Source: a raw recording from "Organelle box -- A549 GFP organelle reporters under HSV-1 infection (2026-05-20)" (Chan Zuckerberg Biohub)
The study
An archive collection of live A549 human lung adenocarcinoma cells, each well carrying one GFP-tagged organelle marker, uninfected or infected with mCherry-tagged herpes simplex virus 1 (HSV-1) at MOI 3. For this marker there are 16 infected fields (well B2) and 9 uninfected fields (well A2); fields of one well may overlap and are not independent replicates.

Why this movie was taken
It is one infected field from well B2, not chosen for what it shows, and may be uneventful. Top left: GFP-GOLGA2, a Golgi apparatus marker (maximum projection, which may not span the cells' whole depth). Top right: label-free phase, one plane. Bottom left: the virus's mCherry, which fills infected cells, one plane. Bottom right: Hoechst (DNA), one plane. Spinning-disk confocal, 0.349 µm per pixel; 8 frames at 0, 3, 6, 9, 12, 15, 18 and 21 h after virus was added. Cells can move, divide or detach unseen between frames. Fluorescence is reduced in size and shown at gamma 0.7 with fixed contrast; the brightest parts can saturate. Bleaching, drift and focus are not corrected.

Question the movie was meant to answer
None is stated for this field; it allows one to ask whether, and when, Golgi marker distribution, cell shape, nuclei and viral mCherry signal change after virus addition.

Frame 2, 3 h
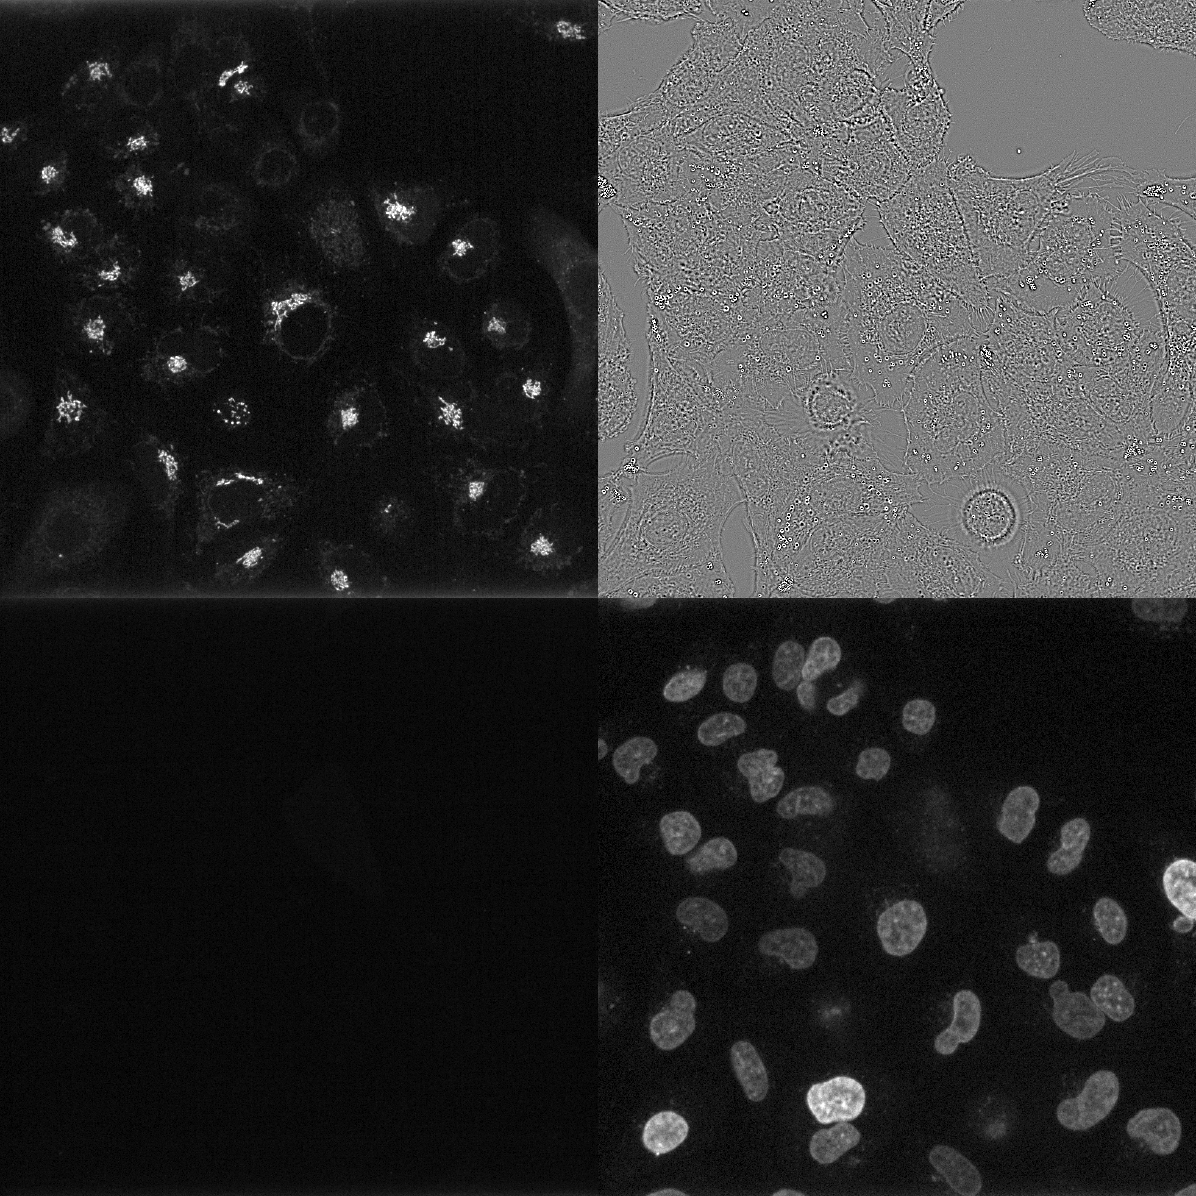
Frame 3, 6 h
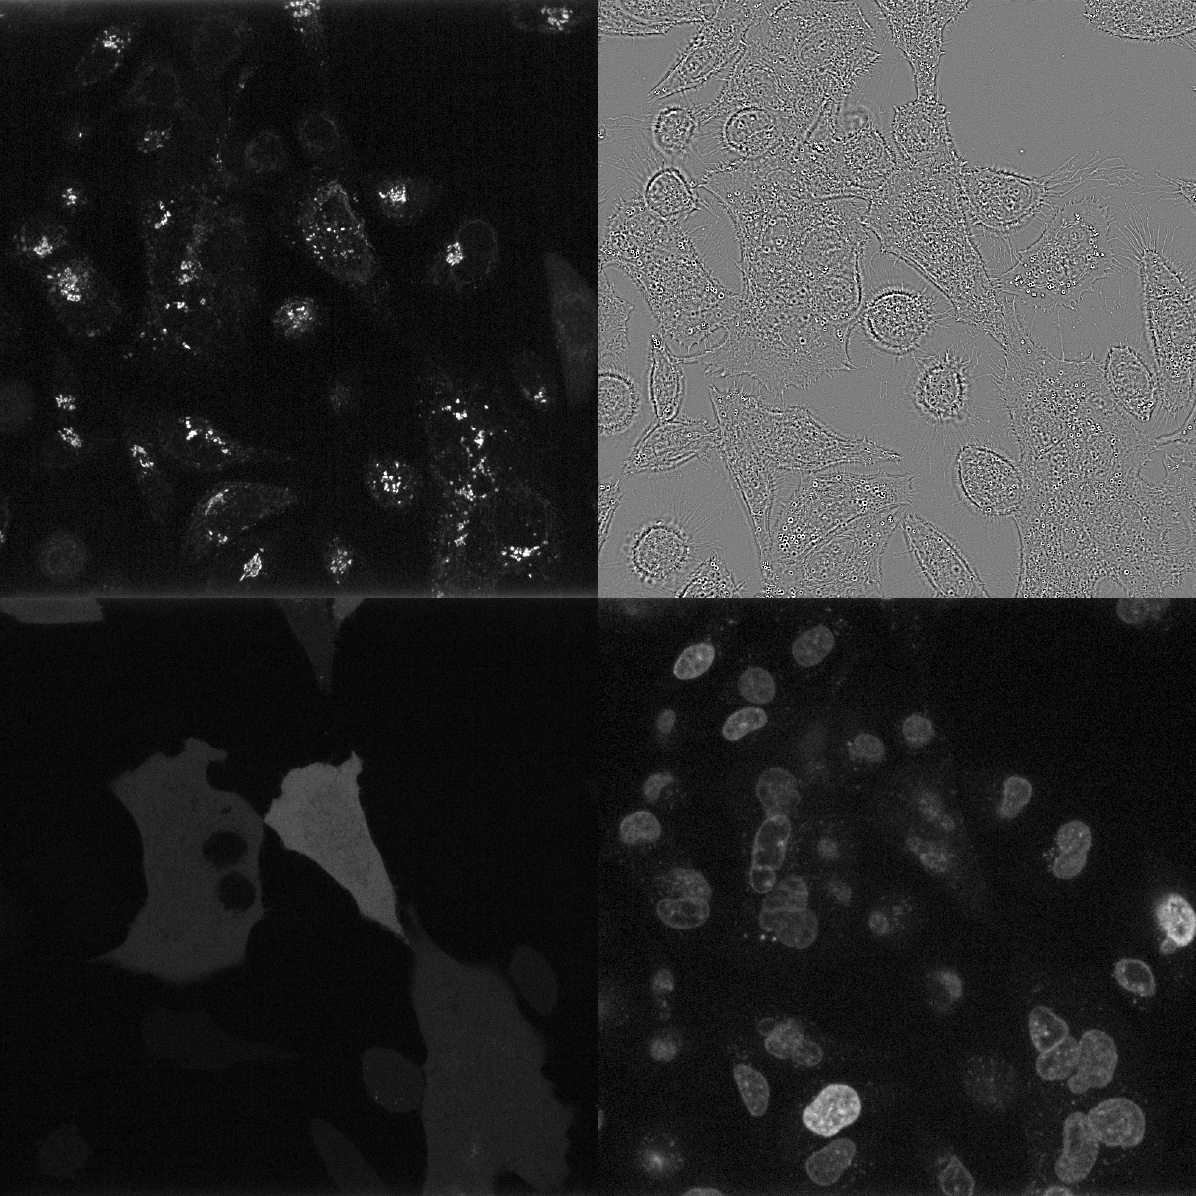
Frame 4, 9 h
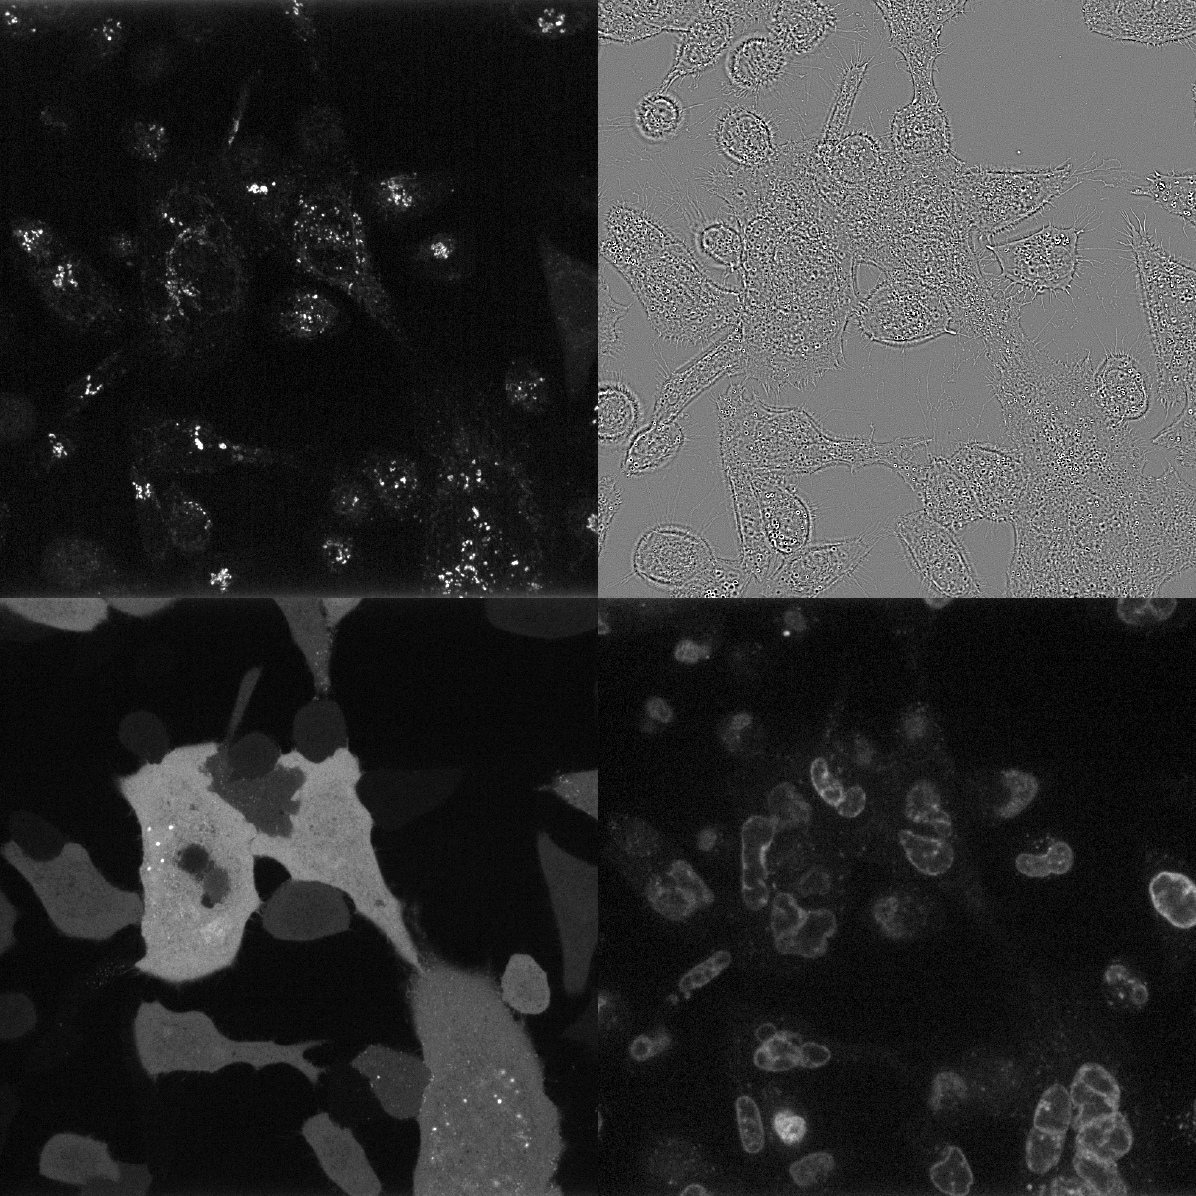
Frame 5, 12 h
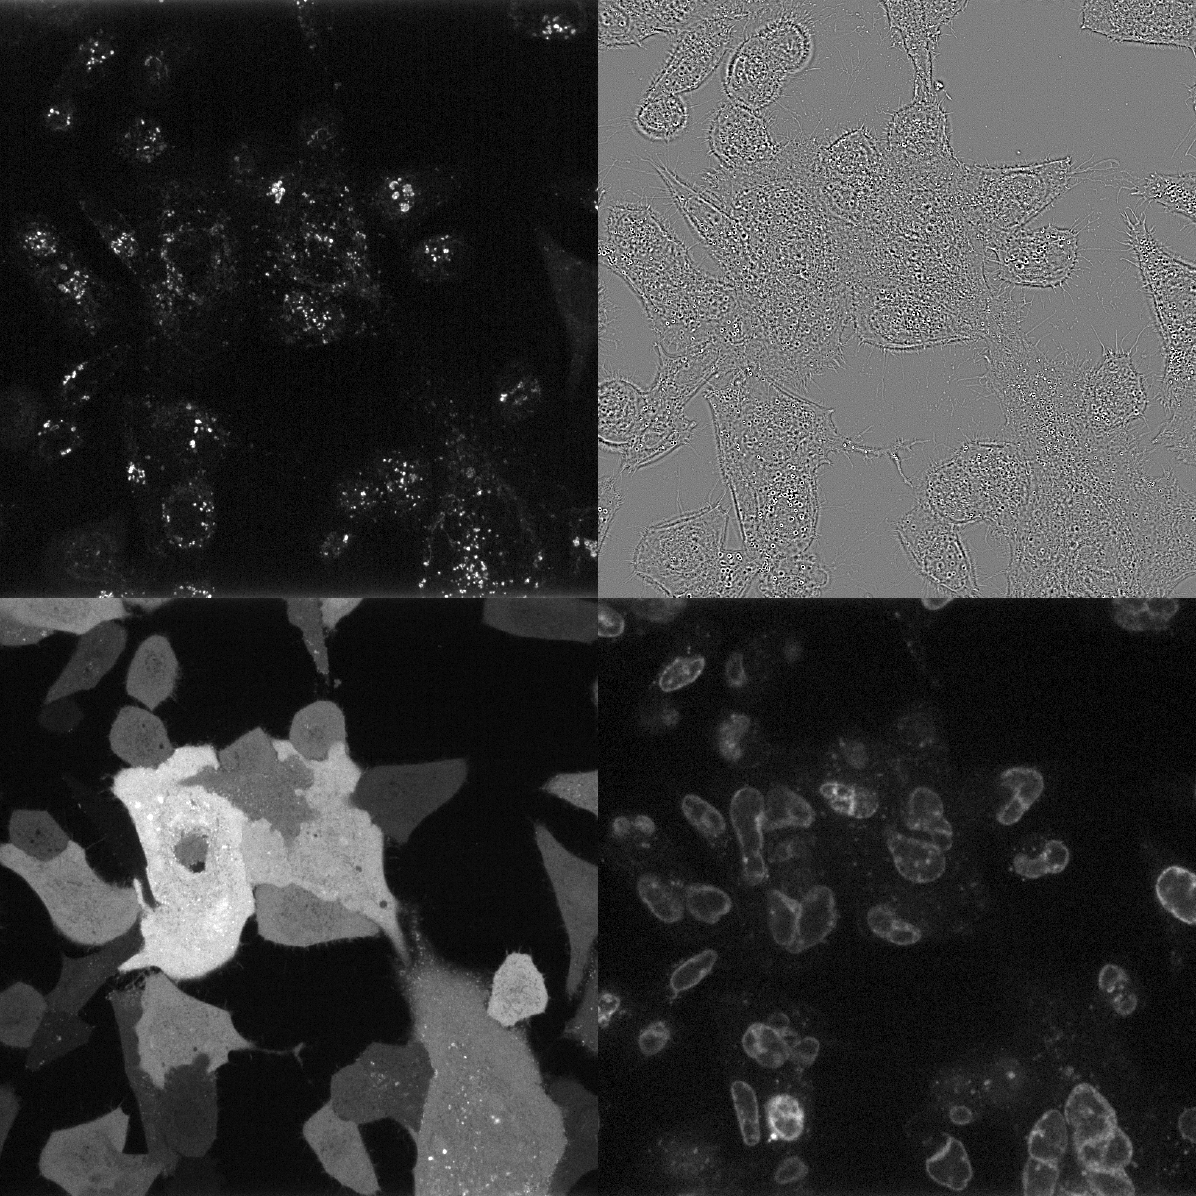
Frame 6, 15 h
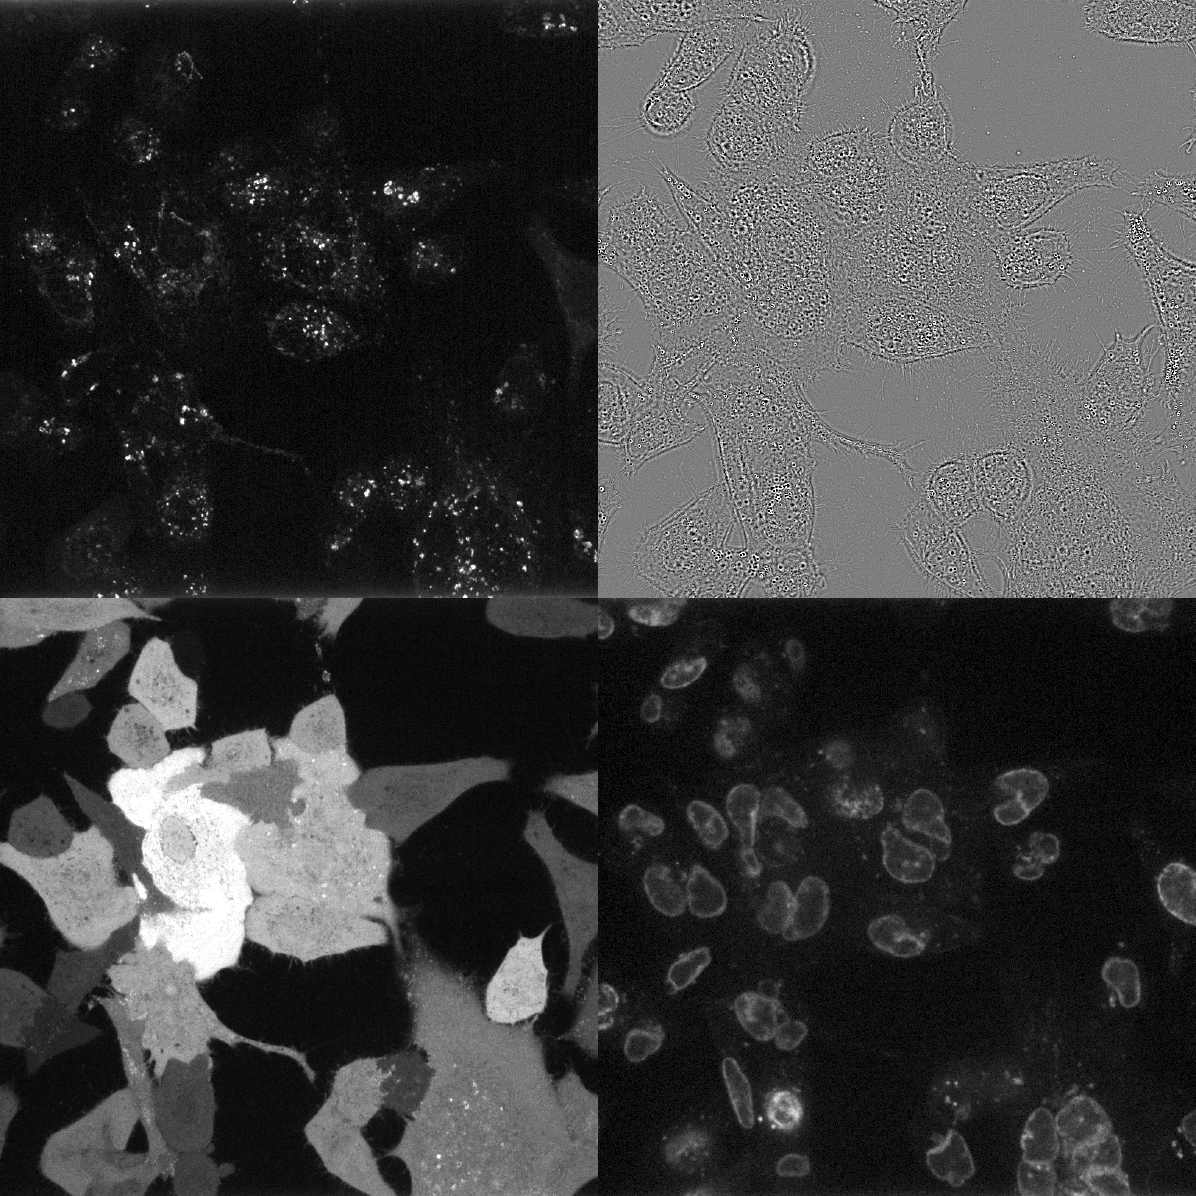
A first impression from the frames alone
Rounding is inversely related to viral expression at 6 h, and cells respread as mCherry rises. Seen: at 6 h the clearly mCherry-positive cells are broad and flat, while many negative cells are rounded or retracted. At 9 h several rounded cells are only faintly positive; by 12-15 h several have flattened while brightening severalfold. HSV cytopathic rounding is usually thought of as increasing with viral expression. Inference: an early response to the inoculum or incoming virus rounds cells, and viral expression may accompany or permit re-adhesion. Cells that express early may simply have rounded and recovered between frames, or be larger and more adherent.

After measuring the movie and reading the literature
Early rounding does not track viral signal
In four fields of one well of lung cells given herpes simplex virus, cells retracted or rounded between about 3 and 6 hours, but at 6 hours rounded cells were about as likely as flat ones to show the viral reporter (15 of 40 against 25 of 75), and later re-spreading varied from cell to cell.

What cannot be tested comes first: there is no mock inoculum, inactivated virus or inhibitor, only one infected and one control well, and 3 h sampling. Cause and mechanism are therefore untested.

The first reader saw dark rounded cells beside bright flat ones 6 h after HSV-1 was added and proposed that rounding opposes viral expression and that cells respread as mCherry rises.

The rounding is seen. Between 3 and 6 h cells pull apart, leaving retraction fibres, and some become compact; the three other infected fields opened do likewise. Two control fields look mostly flat and fill their gaps. The automated rim-contrast index agrees in medians at 6 h (infected 4.99-5.78, controls 3.62-4.17), but the fraction of clearly round nuclei overlaps between wells, and at 3 h one control exceeds every infected field.

The inverse relation at 6 h is not found. Over four fields 15 of 40 compact and 25 of 75 flat cells were positive: odds ratio 1.2, p=0.68, interval 0.54-2.67, so a modest relation either way remains possible. In B_2_5 compact cells were brighter. The index, which separates clear cases with AUC 0.80, shows no correlation at 6 h in any of four fields. Against my reading, at 9 h the correlation is negative in three of four fields, nominally significant in the main one. Of the cells faint at 3 h in B_2_9, two are compact and a large spread one may be faint too.

Respreading is partly borne out. Of nine compact cells with clean outlines, seven enlarged while brightening and two did so by more than half; one shrank from 272 to 179 um2 and one stayed level. Flat cells enlarged in three of five. Small gains may be an outline effect. Since 113 of 115 nuclei are positive by 15 h, brightening accompanies whatever shape does next and cannot show that expression permits re-adhesion.

The best account, an inference, is ordinary HSV-1 contraction with asynchronous reporter onset: 37 of 109 nuclei were positive at 6 h and nearly all later, so a dark round cell at 6 h is mostly one still below detection. A few large bright territories made one field look like a rule.

The nearest paper I opened, PMC7948757, reports HSV-1 rounding by reporter stage with wide variation; onset spread above 3 h is in PMC5671993, and roundness was a tested feature in PMC5676043. Contraction and recovery are described for vaccinia (PMC6249643). Little is left as new beyond the counts.

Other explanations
(1) A contraction-then-respreading programme linked to viral expression. For: 7 of 9 compact cells enlarged, 2 of 9 by more than half; 9 h rho. Against: 2 of 9 did not enlarge; 3 of 5 flat cells enlarged too; no relation at 6 h. About 15% for a subset; causation untested.
(2) Inoculum, medium or handling response, not infection. For: no mock well; control A_2_1 has a transient rise at 3 h (0.40 of nuclei above threshold, higher than any infected field then), so 3 h does not separate infected from control. Against: controls settle and fill in afterwards while infected medians stay raised. About 20% as contributor.
(3) Large spread or multinucleate cells express early or resist rounding. Fits the main field; B_2_9 and B_2_1 contain small compact early expressers. About 20% as contributor.
(4) Mitosis: isolated round cells only; control has some.
(5) Imaging: see tried_and_rejected.

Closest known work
Nearest: PMC7948757 (opened in passages): HSV-1 dual reporter at MOI 3; cells start rounding in stage 3 and are rounded in stage 4, with wide cell-to-cell variation. Same: HSV-1 rounding and asynchrony. Differs: rounding there goes with late gC-mCherry; here many cells are compact before this virus's mCherry is detectable, which may only reflect a different reporter and detection limit. What is left as new: at most the counts.
PMC5676043 (opened in passages): tracked cells; size and roundness tested as features; cell cycle, velocity and local density carried most predictive information. State at infection, not at 6 h.
PMC5671993 (opened in passages): onset of HSV-1 gene expression can vary by more than 3 h between cells.
PMC6249643 (opened in passages): HSV-1-GFP CPE from 8-10 h in HeLa; vaccinia shrinkage-recovery phases; cites early rounding and late flattening in vaccinia (Schramm 2006, not opened).
PMC5425256 (abstract only): vaccinia F11 contraction from 2 h.
PMC2882321 (opened; rounding terms not matched).

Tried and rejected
Could projection or processing make this? Only GFP is a maximum projection and I did not use it; phase and mCherry are single planes. One plane can misjudge cell height, and the phase halo depends on focus, which may explain the control rise at 3 h. Outlines on single-plane mCherry depend on contrast, so part of the small area gains (9-20%) may be edge detection as dim cells brighten. Display contrast makes faint round cells look negative (gain 4). Gamma was inverted; saturation is 0 before 15 h in the main field. 3 h sampling can hide rounding and recovery.
Rejected measures: phase-texture coverage (filled by retraction fibres); leaking flood-fill outlines (T2, T3, T5, parts of T1, T4, O3, O4); watershed redo that cut cells short. Positive fraction is zero at 3 h by construction of the background, so 3 h expressers were judged by eye only.

